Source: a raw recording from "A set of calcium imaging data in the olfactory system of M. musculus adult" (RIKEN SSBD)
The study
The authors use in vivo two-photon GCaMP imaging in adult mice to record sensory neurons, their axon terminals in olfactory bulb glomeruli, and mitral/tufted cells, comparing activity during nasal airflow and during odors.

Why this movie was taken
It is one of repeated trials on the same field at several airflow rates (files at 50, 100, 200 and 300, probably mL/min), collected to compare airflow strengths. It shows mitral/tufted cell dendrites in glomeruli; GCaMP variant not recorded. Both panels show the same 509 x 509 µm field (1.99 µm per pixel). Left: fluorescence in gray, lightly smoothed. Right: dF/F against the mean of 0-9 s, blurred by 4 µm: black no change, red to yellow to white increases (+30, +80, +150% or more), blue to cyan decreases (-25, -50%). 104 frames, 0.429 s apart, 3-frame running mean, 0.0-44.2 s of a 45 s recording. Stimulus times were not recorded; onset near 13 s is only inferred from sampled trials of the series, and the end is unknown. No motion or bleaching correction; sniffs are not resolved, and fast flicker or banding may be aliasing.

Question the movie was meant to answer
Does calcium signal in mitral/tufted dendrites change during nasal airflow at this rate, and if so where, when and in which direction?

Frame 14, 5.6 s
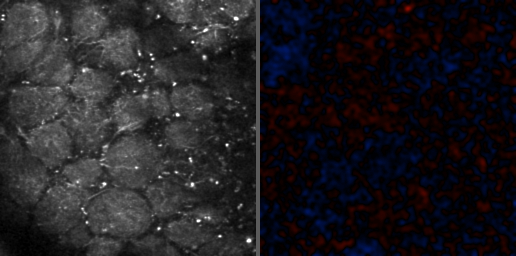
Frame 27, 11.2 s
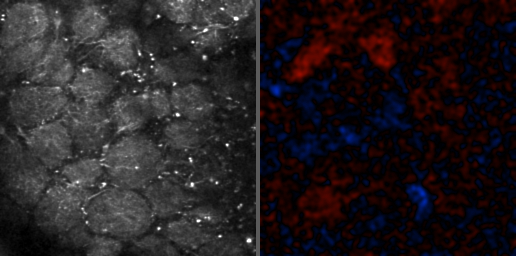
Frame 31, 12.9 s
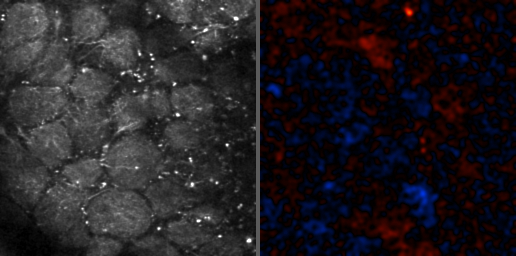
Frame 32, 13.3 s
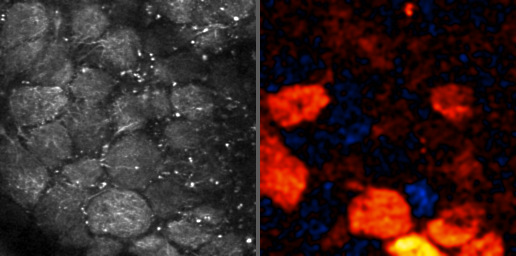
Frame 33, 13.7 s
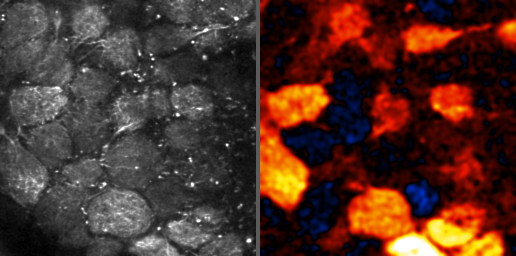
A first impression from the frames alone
Tufts that fluctuate at rest are the ones suppressed by airflow and active again afterwards. Three places show slow, weak changes before airflow: the strip (up at 3.4 s, down near 5.6 s, up at 11.2 s), the glomerulus beside the lower-center one (low at 0 s, slightly up at 6.0 s, low from 8.6 s) and the glomerulus left of the lower-center one (up at 8.6-11.2 s). All three fall below baseline during the response and rise after it, the last again at 36.5-39.1 s. The notes treat resting flicker as background. It may instead mark channels with ongoing sensory input, which leave room for a calcium decrease when that input is lost. The upper left glomerulus also flickers at 6.0 s but is excited, so the rule is not strict. The notes also use 'lower-left glomerulus' for both the resting-active tuft and the strongly excited edge one; these appear to be different.

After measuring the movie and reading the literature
Restless glomeruli are the ones airflow quiets
In one patch of one mouse's olfactory bulb, nine of the ten glomeruli whose calcium signal wavered most at rest went dim on average during airflow, against two of the ten steadiest, but how much a glomerulus wavered did not predict whether it brightened afterwards.

A glomerulus that is silent cannot be silenced. The first reader suspected that tufts wavering before airflow are those that later drop below baseline and become active again. The first link holds in this field; the second, as a rule, does not, and the proposed cause (lost sensory input) cannot be tested with these recordings.

The wavering is real: separated halves of each glomerulus fluctuate together, the field hardly moves and frame averaging does not create the result. Two of the three named places behave as described. The strip's rise at 3.4 s belongs to its neighbour, and the strip is only moderately restless. All three are suppressed late in airflow in six of six movies.

Resting fluctuation measured in other trials predicts the late response of 30 glomeruli in six of six held-out movies (rho -0.46 to -0.68), after allowing for brightness and size; without the three named places it remains in all, though marginal at rate 50. Of the ten most restless glomeruli, nine are suppressed on average and none excited; of the ten steadiest, two are suppressed and four excited. Unselected tiles agree. In the ten always-suppressed glomeruli the fluctuations roughly halve during airflow in all ten, and recover.

Several results limit this. Among never-excited glomeruli, restlessness only weakly relates to the size of the drop (p=0.1). A common floor is seen clearly in five of ten suppressed glomeruli, and other never-excited glomeruli also become steadier. Two glomeruli excited at rate 100 average slightly below baseline in the one rate-300 movie opened, so excited ones may also be suppressed. Restlessness predicts the later rise in only one of six movies.

I favour a floor: active tufts have room to lose calcium. That step is inference. Loss of input is plausible, since suppressed tufts usually lose glutamate drive in another study. But four of the ten suppressed glomeruli are excited first, which inhibition or adaptation would equally give. Unresolved breathing may add to the flicker, although a single shared beat does not fit.

The principle is known. The nearest paper opened reports that mitral/tufted suppression shows only when ongoing activity is high, and another describes glomerulus-specific basal activity that permits decreases. What is left as new is ranking glomeruli by resting fluctuation to predict airflow polarity. The likely source paper (cited) was unreadable and may contain it. This is one field in one mouse: a tidy case of a known baseline effect.

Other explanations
1) Circuit inhibition of active tufts with input intact, about 40% as the cause of the fall. For: 4 of 10 always-suppressed glomeruli (UL2, strip, t5, m10) are excited first by more than 10% on average. Against: PMC8059884 finds MT suppression nearly always accompanied by reduced glutamate. Untested here; compatible with the main explanation. 
2) Loss or adaptation of input, about 35%. For: the other 6 of 10 show mean onset peaks under 10%, with leftLC, L15 and m13 falling with almost no rise; PMC8059884. Against: no direct evidence. Untested here. 
3) Common gain or dilution (detector offset, out-of-focus light), about 10-15%. For: could make SD and dips grow together among suppressed sites, and the offset is unknown. Against: SD falls with onset peak (rho -0.53) and is nearly unrelated to brightness (0.07-0.35). 
4) Aliased breathing as the main source of flicker, about 15%. For: frames cannot resolve breaths; shared components clearly exceed chance in 100_2, 100_4 and 50_3, and slightly in the others. Against: mean pair correlation 0.01-0.50 with no dependence on row separation and no narrow spectral peak. Beats with differing phases are not excluded. 
5) Motion, shot noise, brightness, outline choice or running mean, under 5%: checks.

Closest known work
NEAREST: PMC6597857 (passages opened). Artificial inhalation, GCaMP6f in mitral/tufted cells; says detecting suppression was clearly dependent on baseline activity in individual cells and shows it only when ongoing activity is high; also suppression with clean air. Same: baseline dependence. Differs: cells rather than glomeruli, single inhalations, mostly odor. Left as new: a ranking of glomeruli by resting fluctuation that predicts airflow polarity in held-out trials and at several rates, in one field. 
PMC13116878 (passages opened): stable glomerulus-specific basal activity in awake mice, partly airflow-driven; active glomeruli fluctuate; says this permits graded decreases. Differs: mixed-cell Twitch-2B label; no prediction of airflow polarity from fluctuation in the passages read. 
PMC8059884 (passages opened): MT suppression nearly always accompanied by a glutamate drop; clean-air inhalation can lower ongoing glutamate. Odor study. 
PMC11908152 (passages opened): excitation turning to suppression with concentration; model lets spontaneously active input be suppressed. Odor, not airflow. 
PMC3610170 and PMC7378796 (passages opened): resting activity and sniff locking; no such prediction in the passages read. 
PMC3027679 (not opened; abstract): nasal flow rate reshapes bulbar odor responses.

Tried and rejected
COULD PROCESSING MAKE IT? Three-frame averaging: no, frames three apart give rho -0.39 to -0.72. It does remove fast fluctuation, so only slow flicker is measured. Single optical plane: there is no projection, but out-of-focus light and unknown detector offset could scale both SD and dips. Baseline sharing between SD and response: avoided with held-out trials. Excerpting: none; all 104 frames used. The left panel's gamma was inverted; its contrast clipping affects 0.1% of pixels. 
REJECTED: shot noise (split halves), brightness and size as sole cause, outline selection (tiles), drift. 
CAME OUT AGAINST: fluctuation as predictor of the after-rise; convergence in all suppressed glomeruli (5 of 10); specificity of the shrinkage; graded relation within never-excited outlines. 
CANNOT BE RUN HERE: sensory axons, breathing, other mice. I did not open the second rate-300 movie (limit of five).

